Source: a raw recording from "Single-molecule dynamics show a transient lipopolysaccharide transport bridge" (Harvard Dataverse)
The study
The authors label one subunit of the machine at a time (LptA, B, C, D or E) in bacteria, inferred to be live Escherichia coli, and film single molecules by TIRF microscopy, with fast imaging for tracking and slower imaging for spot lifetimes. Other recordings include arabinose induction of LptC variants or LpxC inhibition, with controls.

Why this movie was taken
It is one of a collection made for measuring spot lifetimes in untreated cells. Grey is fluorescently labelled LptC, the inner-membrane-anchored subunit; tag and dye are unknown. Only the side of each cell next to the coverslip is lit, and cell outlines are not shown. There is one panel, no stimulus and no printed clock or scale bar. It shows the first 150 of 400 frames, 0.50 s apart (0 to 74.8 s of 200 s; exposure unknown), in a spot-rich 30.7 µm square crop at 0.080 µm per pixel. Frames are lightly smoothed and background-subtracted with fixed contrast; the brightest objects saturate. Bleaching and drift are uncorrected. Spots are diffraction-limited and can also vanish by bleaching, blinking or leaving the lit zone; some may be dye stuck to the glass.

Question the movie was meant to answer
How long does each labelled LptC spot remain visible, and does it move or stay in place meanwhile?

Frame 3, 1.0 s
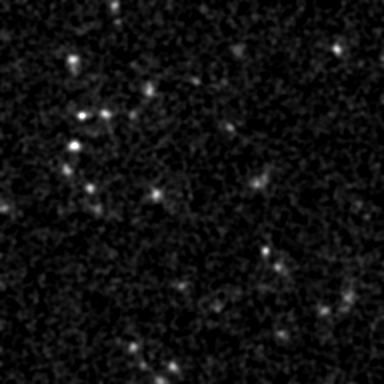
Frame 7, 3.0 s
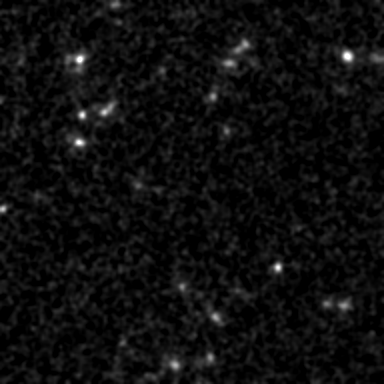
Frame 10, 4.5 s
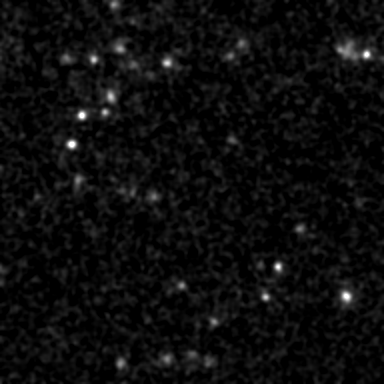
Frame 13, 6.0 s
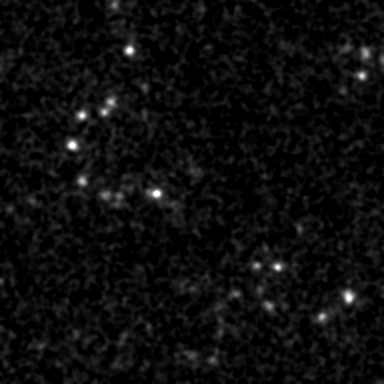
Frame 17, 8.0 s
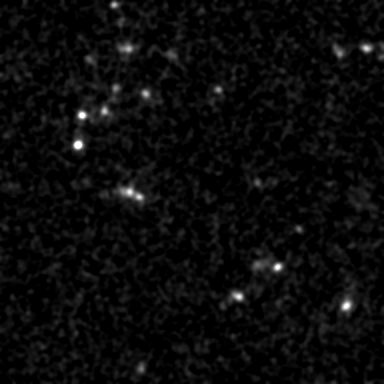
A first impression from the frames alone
One small patch lights up repeatedly across almost the whole movie, with dark intervals between. Seen: the notes pick up this site from about 31 s, but the contact sheets show a spot there, by eye within about 0.3 µm, at 1.0, 2.0, 8.0, 13.6, 15.6, 21.1, 31.6, 34.1, 36.1, 38.2, 51.2, 57.2 and 68.3 s. It is empty or faint at 4.0-6.0, 12.0-12.6, 17.1-19.1 and 46.7-49.2 s. Seen from all the frames together: positions scatter little sideways (about 0.5 µm) but over about 1.5 µm lengthwise. Inference: a long-lived outer-membrane LptA-LptDE end could be captured by successive LptC molecules, so the dock outlives each LptC stay. The elongated scatter also fits the narrow lit footprint of one cell, in which any passing LptC would appear. Repeated blinking of a few dyes is a third reading.

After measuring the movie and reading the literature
LptC molecules may keep stopping at one spot
In one bacterium chosen by eye, 8 of 18 brief stops by labelled LptC molecules over 70 seconds fell within 120 nm of one point, more than chance gives in that cell, but whether these are new molecules reaching a fixed docking place or one dye blinking is not settled.

The tests that would decide this could not be run: dark times of the dye in fixed cells, a second colour on LptD or LptA, and frames 151-400. One test that could be run came out against it: molecules are not seen in the cell before onsets more often than at other times (0.67 against 0.67).

LptC sits in the inner membrane and must meet LptA and outer-membrane LptDE to move LPS. If the outer end stays put, LptC should stop repeatedly at the same places. The patch is first of all a cell: one of about a dozen similar rods, with localisations filling a 2.4 µm footprint. Seven of the reader's 13 bright times are molecules elsewhere in that cell, and 3 of 4 "empty" periods contain detected molecules.

Within it is a tighter site. Eight of 18 stops, frames 5 to 140, fall within 120 nm, against 2.4 expected from the cell's own localisations; visits more than 5 s apart number 5 against 2.2. Steps are about half as long there. With stops of at least three frames the result falls to p = 0.03-0.11. The cell was chosen by eye; it is the strongest of 12, and 6 of 12 reach p < 0.05 uncorrected.

New molecules or one blinking dye? For new molecules: others are detected beyond 560 nm in 12% of on-frames against 40% of off-frames (p = 0.007), and 2 of 12 onsets show an approach, one with an uncertain link. For blinking: 9 of 12 visits leave no molecule two frames later, 12 of 12 injected blinkers also lowered detection of others through masking (none as strongly significant), and 0 of 3 other recurring sites in this movie show the exclusion. Off-cell dyes relight little, but only four were traced. Mid-cell brightness may add to the contrast.

Processing: the repeats come from single frames, not a projection. Smoothing and enlargement cannot place spots seconds apart at one point, and the trace reaches background in gaps, so a residual background spot is unlikely. Saturation and masking do bias brightness and neighbour counts, and the spot-rich, 75 s excerpt favours finding such a site.

One other LptC movie has a partial analogue; none passed the full test. Repeated stops at a fixed place are seen in one cell; fresh molecules as the cause are about 45% likely, and an LptDE/LptA dock about 20% and untested. The nearest opened work shows fixed outer-membrane partners restricting TolA, and LptD islands. The source paper could not be opened.

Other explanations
1. One bound or stuck LptC dye blinking, about 25%: explains fixed position, vanishing in place and unremarkable onsets. Against: exclusion beyond what injected blinkers gave, and 2 approach tracks. Of 4 off-cell spots traced, 3 mostly glow in one long period with little clean relighting ((182,286), (299,229), (42,345)); the fourth, (118,21), flickers around a dim steady level. Four spots on glass are not a dark-time control for dyes in cells.
2. Cell footprint alone plus selection among about 30 cells, about 15%: explains 7 of the reader's 13 times, but poorly 8 of 18 stops within 120 nm.
3. Geometry, about 10%: the site is at mid-cell and spots are brighter there (median 196 against 75-150). Hot spots of the other cells lie at 0.07-1.02 of cell length, and a broad light gradient should not give 50 nm repeats.
4. A local corral or another inner-membrane partner: within the 45%, not separable from an LptDE dock.
5. Two molecules together at frames 69-74 (amplitude about 300, two spots at frame 76): saturation prevents a count.

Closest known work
PMC5852019 (opened, passages) is nearest: single-molecule TIRF shows inner-membrane TolA restricted by colicin-bound immobile outer-membrane proteins through transient connections. Same principle; different system, and no successive visits to one site in the passages read.
PMC11912417 (opened, passages): LptD forms islands distributed over the E. coli outer membrane; LPS and OMPs immobile. Would supply a fixed dock; LptC not followed.
PMC10842706 (source, could not be opened): same data; transient bridge by title.
PMC12498426 (opened, passages): calls bridge domain interactions transient. PMC12738788, PMC13742822, PMC10794137 (opened, word searches): nothing found on site re-use. PMC8727689 (abstract only): Lpt complex stability.
Left as possibly new: successive LptC stops at one place within a cell, seen clearly in 1 cell.

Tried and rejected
Drift as the cause: corrected with two anchors. First exclusion test (12% against 55%; summed 80 against 149 over main): biased because a bright spot hides neighbours; replaced by wider exclusions and injected blinkers, which left p = 0.007 and showed residual masking. Mid-cell bias in all cells: not seen. Onset preceded by a nearby molecule: not above baseline. Global excess of recurring stops: not relied on. Sites (64,167), (346,307), (238,50) in main and all but one in other movies: no exclusion signal. My earlier statements that the 2.0 s event is away from the site and that most visits end with immediate disappearance were wrong and are corrected: frame 5 is at the site; 5 of 12 visits leave nothing in the next frame, 9 of 12 nothing two frames later. Not run: frames 151-400, fixed-cell dark times, cluster null in other movies.

